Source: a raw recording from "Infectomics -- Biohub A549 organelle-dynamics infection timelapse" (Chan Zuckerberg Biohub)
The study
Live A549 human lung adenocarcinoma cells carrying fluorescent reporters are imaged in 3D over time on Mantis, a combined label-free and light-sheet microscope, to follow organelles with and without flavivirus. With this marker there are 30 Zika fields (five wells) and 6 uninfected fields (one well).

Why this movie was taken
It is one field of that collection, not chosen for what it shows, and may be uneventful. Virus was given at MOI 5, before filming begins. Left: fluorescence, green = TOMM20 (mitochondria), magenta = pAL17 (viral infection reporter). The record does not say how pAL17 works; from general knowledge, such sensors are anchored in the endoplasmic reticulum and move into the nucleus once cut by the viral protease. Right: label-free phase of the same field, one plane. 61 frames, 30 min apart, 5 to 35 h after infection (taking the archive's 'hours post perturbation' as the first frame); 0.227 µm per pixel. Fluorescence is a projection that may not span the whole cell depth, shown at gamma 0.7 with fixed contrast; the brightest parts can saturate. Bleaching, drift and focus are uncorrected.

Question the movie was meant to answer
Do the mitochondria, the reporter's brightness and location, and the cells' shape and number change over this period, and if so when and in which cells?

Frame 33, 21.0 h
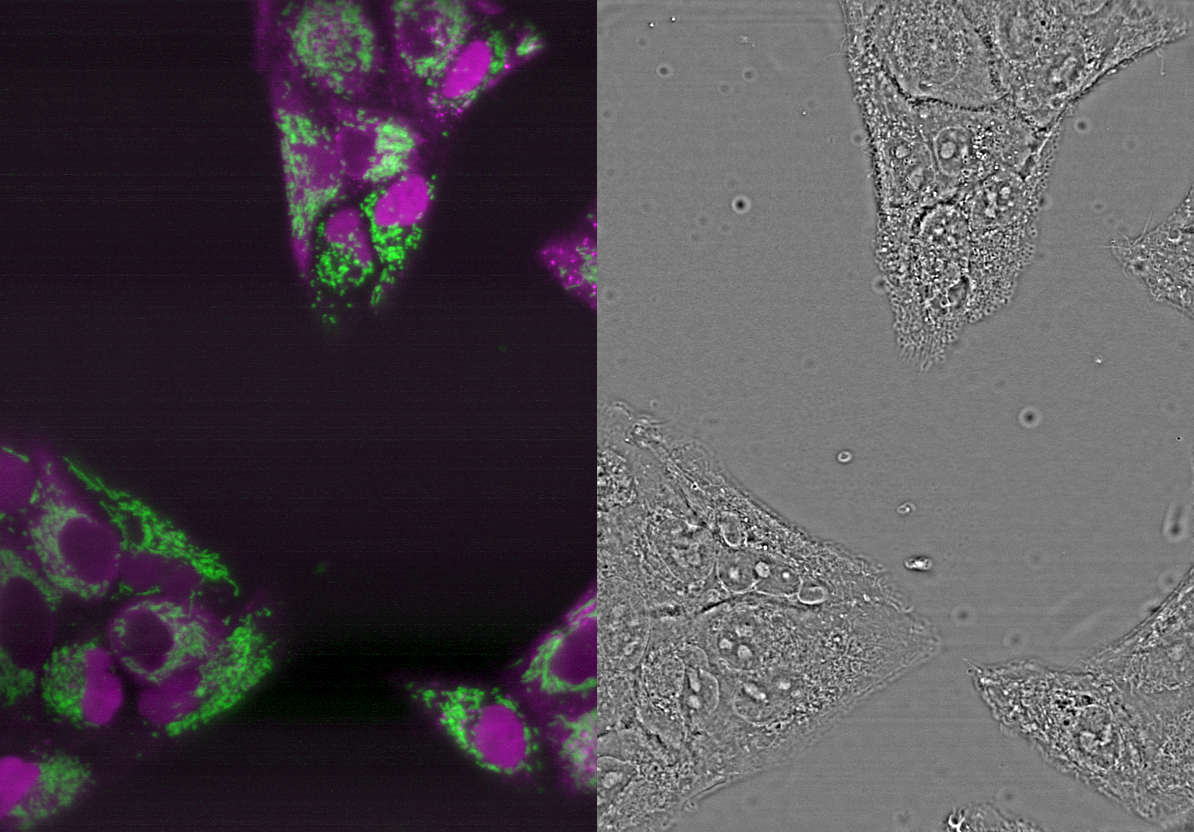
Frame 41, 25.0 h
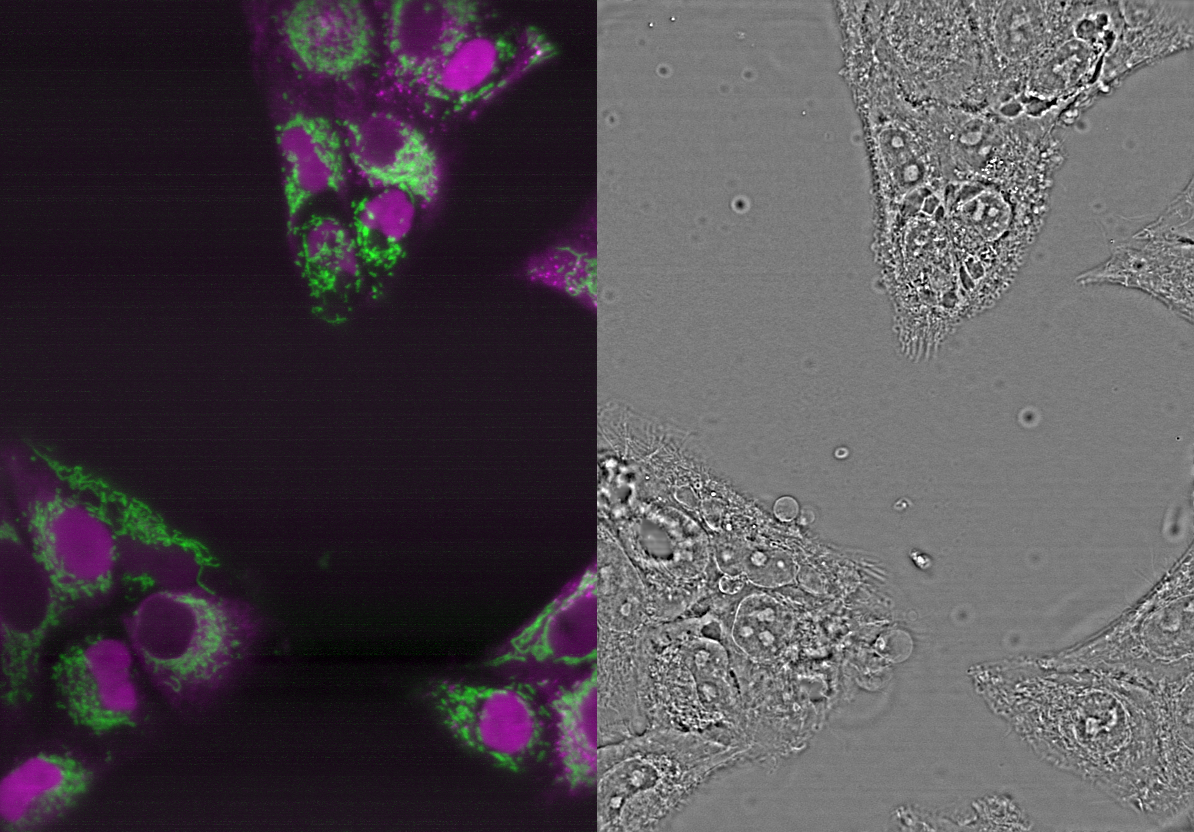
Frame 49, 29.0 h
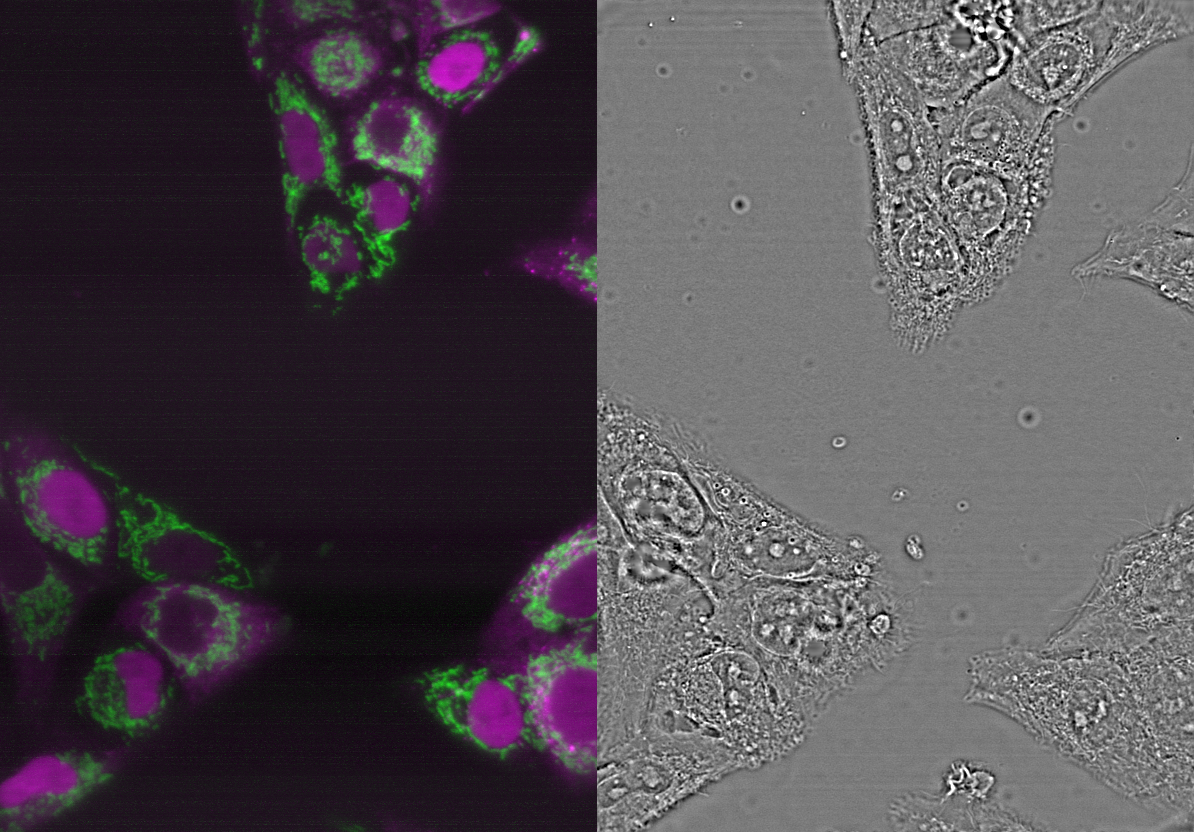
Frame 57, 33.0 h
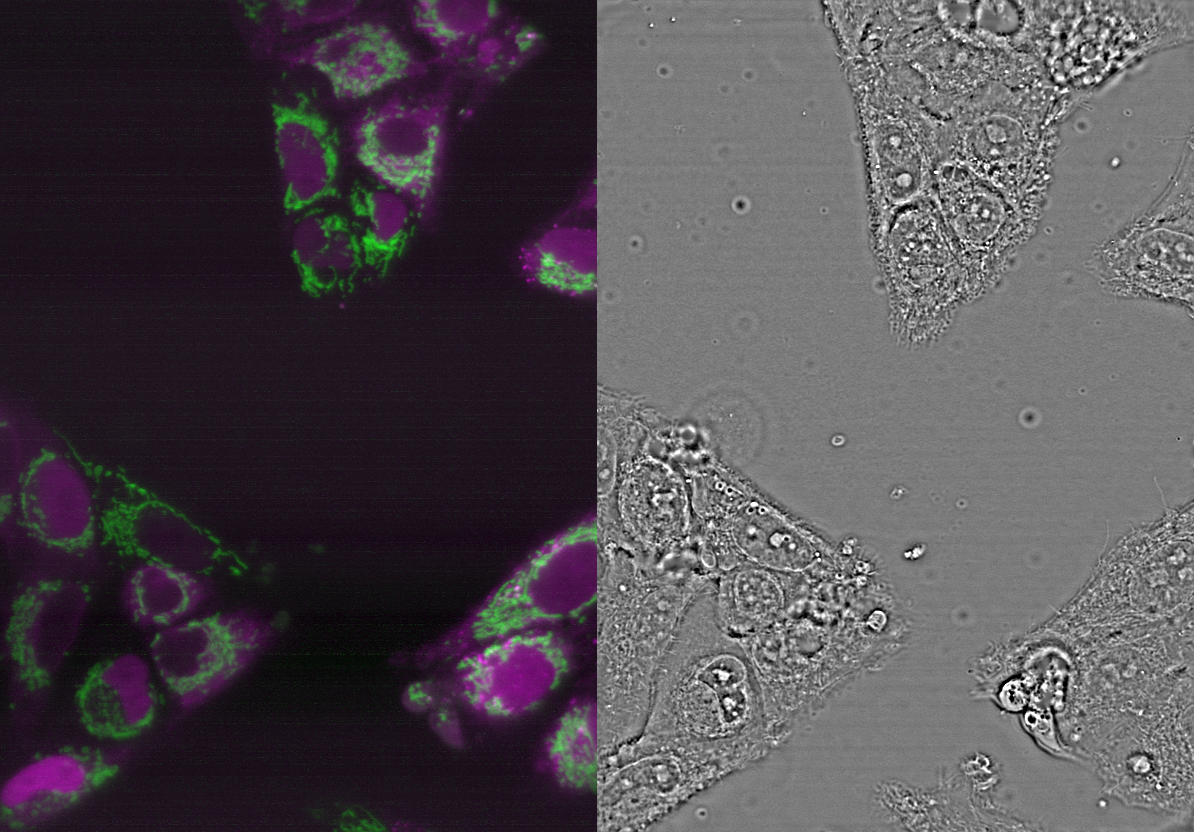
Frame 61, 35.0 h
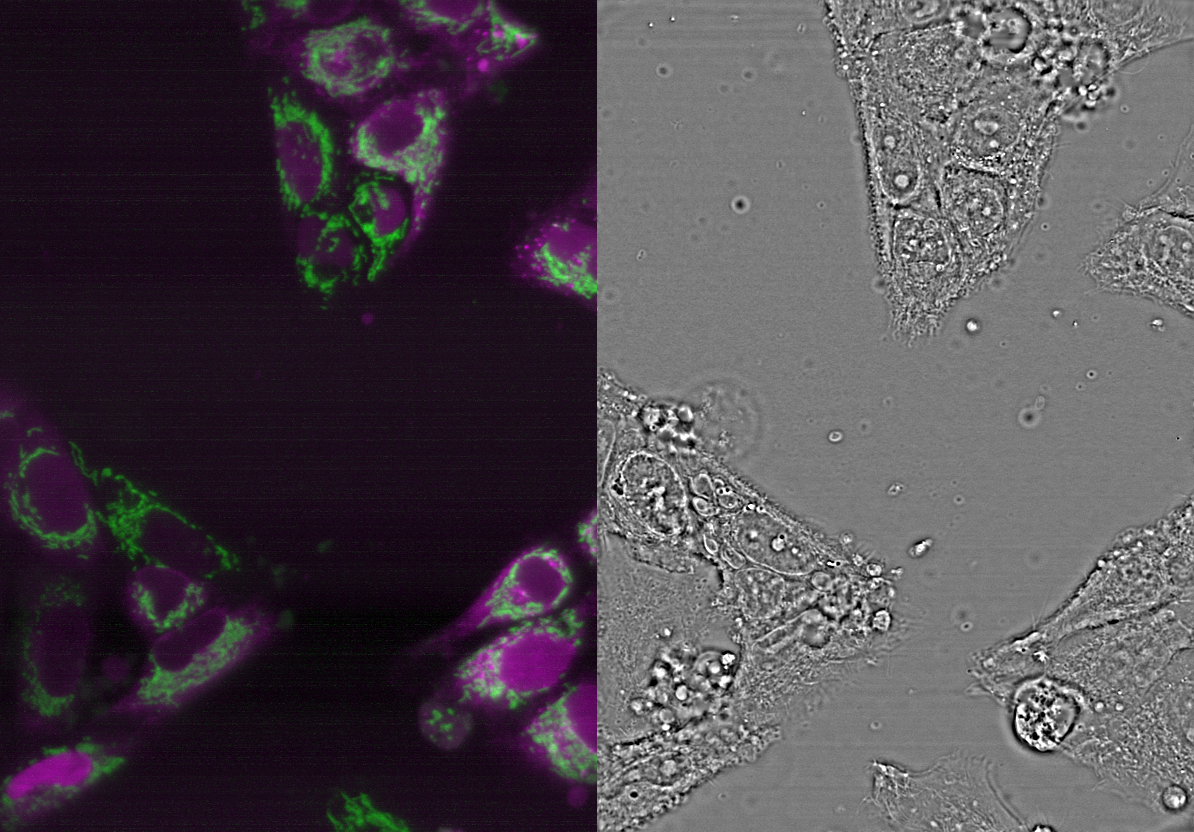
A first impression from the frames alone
Membrane-anchored TOMM20 vanishes within about half an hour in ballooning deaths, before the last nuclear pAL17. Seen: at 23.5 h the near-edge cell has already lost its dense TOMM20 mass, while a shrunken pAL17-positive nuclear body is still present. Small pAL17 remnants without TOMM20 also remain at 33 h and 35 h in the other two deaths. The cell across the gap, which shrinks and fragments its nucleus, keeps TOMM20 dots from about 30 to 35 h. Established: plasma membrane rupture releases soluble protein, but TOMM20 is anchored in the outer mitochondrial membrane and should stay with the corpse. The notes' 'contents leaked out' therefore explains the reporter loss but not the mitochondrial loss. Inference: the fluorescent tag may be cut off or quenched, mitochondria may be expelled or dispersed, or swollen mitochondria may dilute the signal. The order of loss could separate death pathways without any added dye.

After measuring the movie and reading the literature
Mitochondria of dying cells may leave the view
When Zika-exposed cells die by bubbling, their mitochondrial signal can drop sharply within one 30-minute frame, but in 3 of 6 such deaths examined in other fields it wholly or partly came back, so the cell may have moved out of the imaged depth rather than destroyed its label.

What cannot be tested here comes first. The 3D stack is not available, and in none of the three dying cells of this movie (0 of 3) did TOMM20 come back. The explanation below is drawn from deaths in other fields.

Seen: all three cells lose most of their mitochondrial signal in one half-hour step. In the near-edge cell background-subtracted TOMM20 falls from 307 to 65 and then 21, while its shrunken nucleus keeps pAL17 for one more frame. That order holds in 1 of 3: in the upper-island cell both signals fall about 60% in the same step, and in the crescent-nucleus cell both disappear together. Saturation, bleaching and field-wide focus do not explain it.

Six blebbing deaths elsewhere, chosen for viewing, give mixed outcomes. In one (B3) TOMM20 falls from 340 to 69 while the faint nucleus stays visible, then returns to 367 when a corpse full of dots appears at that spot, and is lost again three frames later. In two it returns partly: 761 to 181 to 433 in A4, and weakly in B4. In two it stays visible while dimming, and in one (A4) it fades without return in the three frames viewed. A label that had been cut or scattered should not return in 30 minutes, so at least the clearest case points to corpses moving in and out of the projected depth. The projection, which may not span the whole cell, could thus have produced the original finding. This is inference, about 60% for the main-movie cells.

Against it: the near-edge cell's signal stays absent for six frames; two recoveries are incomplete; the phase texture measure does not distinguish missing from returned signal; and rounded dividing cells stay in view, so lifting and not only rounding is required. In-view corpses dim and show diffuse green, so true loss or redistribution remains possible (about 25% as main cause); blur and autofluorescence are alternatives there. The control field gave no blebbing death among events viewed, so virus dependence is untested.

Known: organelles stay inside pyroptotic macrophage corpses while soluble proteins leave (PMC10611922), and Zika-infected A549 cells shrink and bleb (PMC7349056). The record has no paper. That order of loss separates death pathways is not supported: 5 of 6 blebbing deaths elsewhere keep or regain some TOMM20, as the shrinking cell does, and no dye or inhibitor identified the type of death.

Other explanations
1. True loss or redistribution of the tag (cleavage, quenching, release). For: A never returns; in-view corpses dim (B_3_0001 frames 21-25: 796, 516, 351, 340, 311) and show diffuse green in blebs; the A3 corpse is diffuse green around vacuoles by frames 36-38; A_4 frame 28 fades without return. Against: puncta persist for hours in some corpses, and the measured dimming is more gradual than the fall in A. About 25% as the main cause in A-C; likely a minor contributor.
2. Expulsion or dispersal of mitochondria. Against: only a few dots around A; puncta stay inside other corpses. About 8%.
3. Swelling that dilutes the signal. Against: totals, not only peaks, fall about five-fold. About 4%.
4. Bleaching, field-wide focus loss or missing frame. Against: neighbours stay sharp, background constant. About 3%.
5. Two death pathways separated by order of loss: not shown. Order is readable in 1 of 3 main deaths, and 5 of 6 blebbing deaths elsewhere keep or regain some TOMM20, as the shrinking cell does. No dye or inhibitor was used, so death type itself is untested.

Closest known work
Nearest: PMC10611922 (passages opened): pyroptotic RAW 264.7 cells release soluble proteins but retain mitochondria (MitoTracker, SMAC). Agrees with TOMM20 puncta retained in corpses here; differs in cell, trigger and marker. Left as new: only the unproven possibility that TOMM20 label becomes diffuse in Zika-exposed corpses.
PMC7349056 (passages opened): Zika-infected A549 cells show shrinkage and blebbing, cleaved PARP and caspase-3/7 activity, strongest in RIG-I knockouts at 4 days and low MOI. Same cell line and virus species; no mitochondrial marker imaging in the passages read.
PMC10329692 (passages opened): blebbing and mitochondrial fragmentation followed live in ethanol-treated neuronal cells with cytochrome c-GFP; no virus.
PMC6274649 (not opened, abstract): oxidised Tom20 in GSDME pyroptosis; abstract does not mention signal loss.
PMC13398926 (not opened, abstract): mitochondria of rounded mitotic cells are hard to image because of 3D shape.

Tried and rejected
An automatic finder of phase-texture jumps with TOMM20 change gave too many mitoses and debris to serve as a death count; it only picked events for viewing, so event numbers are not rates. Wide boxes around A, B and C included neighbours; tighter boxes were used. Several candidates proved to be mitoses or rounding (B3 frame 30, B4 frame 33, A4 frame 44, control frame 32); they serve as cases where rounding keeps TOMM20. Later frames of the B3 frame-22 box and the B box are contaminated by neighbours. The phase fine/coarse ratio was tried as a depth measure and rejected, since it does not separate missing from returned TOMM20 in B_3.

